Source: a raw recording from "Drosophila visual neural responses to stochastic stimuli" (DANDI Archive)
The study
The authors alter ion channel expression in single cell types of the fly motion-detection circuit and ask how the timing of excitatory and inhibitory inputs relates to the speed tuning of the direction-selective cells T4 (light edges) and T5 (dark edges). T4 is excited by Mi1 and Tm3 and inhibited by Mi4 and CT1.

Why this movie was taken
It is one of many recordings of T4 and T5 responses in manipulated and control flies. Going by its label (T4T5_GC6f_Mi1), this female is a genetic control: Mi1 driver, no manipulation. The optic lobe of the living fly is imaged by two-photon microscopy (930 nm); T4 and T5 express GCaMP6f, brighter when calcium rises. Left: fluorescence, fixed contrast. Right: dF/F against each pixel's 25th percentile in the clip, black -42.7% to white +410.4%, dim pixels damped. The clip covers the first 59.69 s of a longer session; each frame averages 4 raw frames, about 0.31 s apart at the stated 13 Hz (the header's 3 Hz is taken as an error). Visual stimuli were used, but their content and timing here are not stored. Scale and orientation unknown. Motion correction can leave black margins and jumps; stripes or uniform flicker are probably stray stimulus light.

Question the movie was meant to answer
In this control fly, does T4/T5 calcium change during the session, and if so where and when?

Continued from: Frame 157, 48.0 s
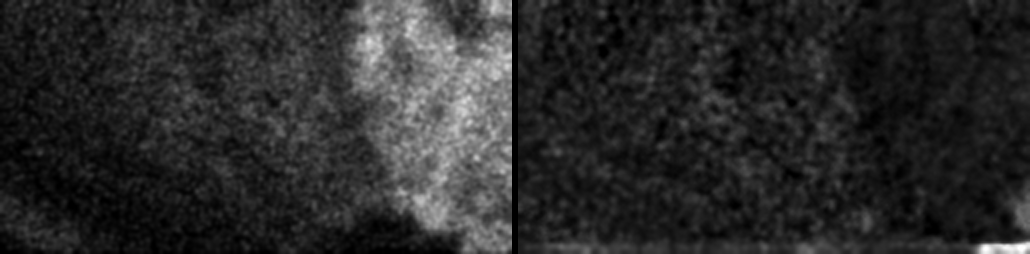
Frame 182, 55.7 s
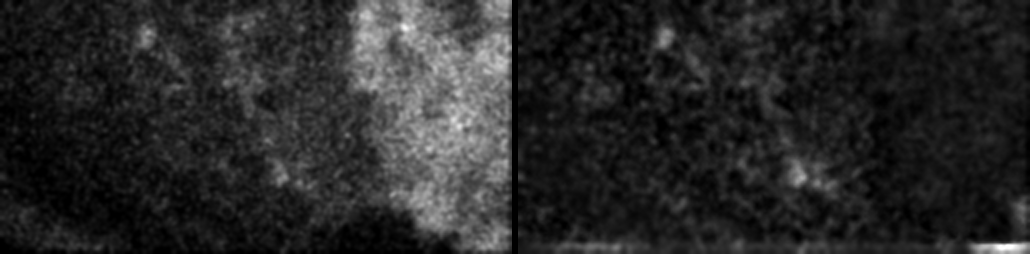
T4/T5 calcium returns in scattered, changing groups of the dim region rather than in one clear passage. An oblique strand on the farther path, ending in a compact spot, is active on and off at 48.6–49.8 s, with a weaker patch nearer the bright mass. Both have faded by 50.5 s, and the tissue stays nearly silent until 52.9 s. At 53.2 s an oblique band on the nearer path lights up near the mass's lower border, and 0.3 s later two groups near the upper margin, one on each path, join it. Activity at the band is reduced to small spots at the tip-facing end at 54.5 s, then returns as a strong cluster at 55.4 s.

At 55.7 s another spot, probably a terminal, brightens on the farther path near the upper margin, in raw fluorescence too, with faint strands between the groups. Separated cells are therefore active together, the lower group slightly ahead both times, so a stimulus with several features or spontaneous activity is possible. Stray light is at its lowest level here, so the screen is probably dark. The mass's edge moves little and its dF/F stays low, arguing against displacement, although slight refocusing could contribute.

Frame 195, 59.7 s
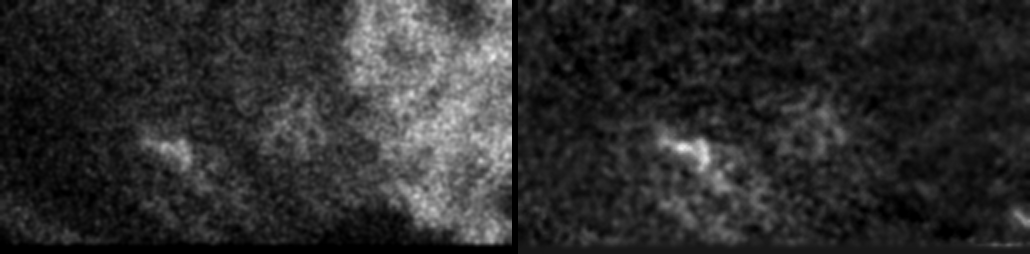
T4/T5 calcium shifts between groups, settles, then starts another outward passage as the clip ends. The band near the mass's lower border fades after 56.0 s, while the spot near the upper margin lasts to 56.6 s and a new spot on the farther path becomes a thin strand running toward the lower border. At 57.2–57.8 s diffuse patches brighten together along both paths and the lower corner strip rises too, a broad event like those at about 9 s and 33 s; light outside the tissue rises as well, so stray stimulus light may add to it. The patches are lost by 58.5 s. At 59.1 s an oblique band on the farther path and a curved group on the nearer one light beside the bright mass's tip; the band lies farther out at 59.4 s, and by 59.7 s it is a strong hooked cluster well away from that border, with a diffuse patch at similar depth on the nearer path.

This order matches 11.1–11.7 s, 48 s earlier, and 23.1–23.7 s, so a stimulus moving the same way probably drives the same cells. The hook may be several terminals with neighbouring visual fields. Raw fluorescence rises too, and the mass moves far less than the activity, so displacement cannot explain the cluster, although changing mottling near the mass's upper margin suggests slight refocusing.

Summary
T4 and T5 compute motion direction from the timing of their inputs. When excitation prevails, they depolarise, calcium enters and GCaMP6f brightens. Here calcium rose in brief episodes across the dim region, where small groups of processes lit in turn and fell back within about a second. Activity passed outward along two paths, from the bright mass's lower border to the upper margin, at 11.1–13.2 s and 23.1–25.2 s, and began again at 59.1–59.7 s. It passed inward at 33.5–35.7 s and 45.5–47.7 s. Each complete passage lasted about 2–2.5 s. Broad, nearly simultaneous rises came at 8.3–9.8, 32.3–33.5 and 57.2–57.8 s. Local groups were active before 6.5 s, at 27.7–31.4 s and at 48.6–56.6 s. Calcium stayed near rest at 14.5–22.2 s, apart from one small spot, and at 36.9–45.2 s. A moving stimulus crossing neighbouring receptive fields is the likeliest cause. The bright mass changed little in dF/F, except at an edge spot.

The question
Yes: T4/T5 calcium changes repeatedly in this control fly, mainly in the dim region, probably the lobula plate, along two roughly parallel paths. Activity moved much farther than tissue landmarks, so displacement cannot explain it. Two other Mi1 control flies show their main episodes at the same clip times, near 11–14, 23–25, 33–36, 46–47 and 59 s, which makes visual drive very likely although the stimulus record is missing. Stray light was higher at 14–21 and 36–41 s than at 26–31 and 50–55 s, a pattern much clearer in a Tm3 control. Light edges around 11, 33 and 59 s and dark edges around 23 and 46 s would explain it. The border streak follows tissue movement. The movie answers where and when, but cannot show layer identity, speed tuning or the effect of a manipulation. Absolute times rest on the 13 Hz rate.

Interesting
1. On the farther path, outward and inward passages used different, neighbouring strips: both inward ones lay nearer the bright mass, and passages in the same direction overlapped far more than those in opposite directions. T4/T5 subtypes with opposite preferred directions end in adjacent lobula plate layers (PMC8769539), so two such layers are probable. Confidence in the shift is good, in its cause moderate. Layer markers would test it.

2. The lower corner strip brightened in the broad rises and in the passages at 11–13 and 33–35 s, but hardly at 23–25 or 46–47 s. A similar rim in two other Mi1 controls also responded strongly at 11–14 and 33–36 s and little at the other two times. T4 dendrites lie in medulla layer 10 and answer only light edges (PMC7240302), so the strip may be that layer; confidence is moderate. T4-only and T5-only drivers would separate these. The broad rises precede the proposed light edges and explain why the nearer path seemed to move the other way at 33–34 s; their cause is unknown.

3. The bright mass kept high baseline fluorescence with little dF/F. It may contain cell bodies, or its baseline may hide small responses; confidence is low. Its edge spot brightened at 24 and 34 s, during passages, yet also stayed bright in the quiet after 36 s, so calcium and focus drift are both possible. The whole mass also lost about 15% of its fluorescence by the end. A structural marker would help.

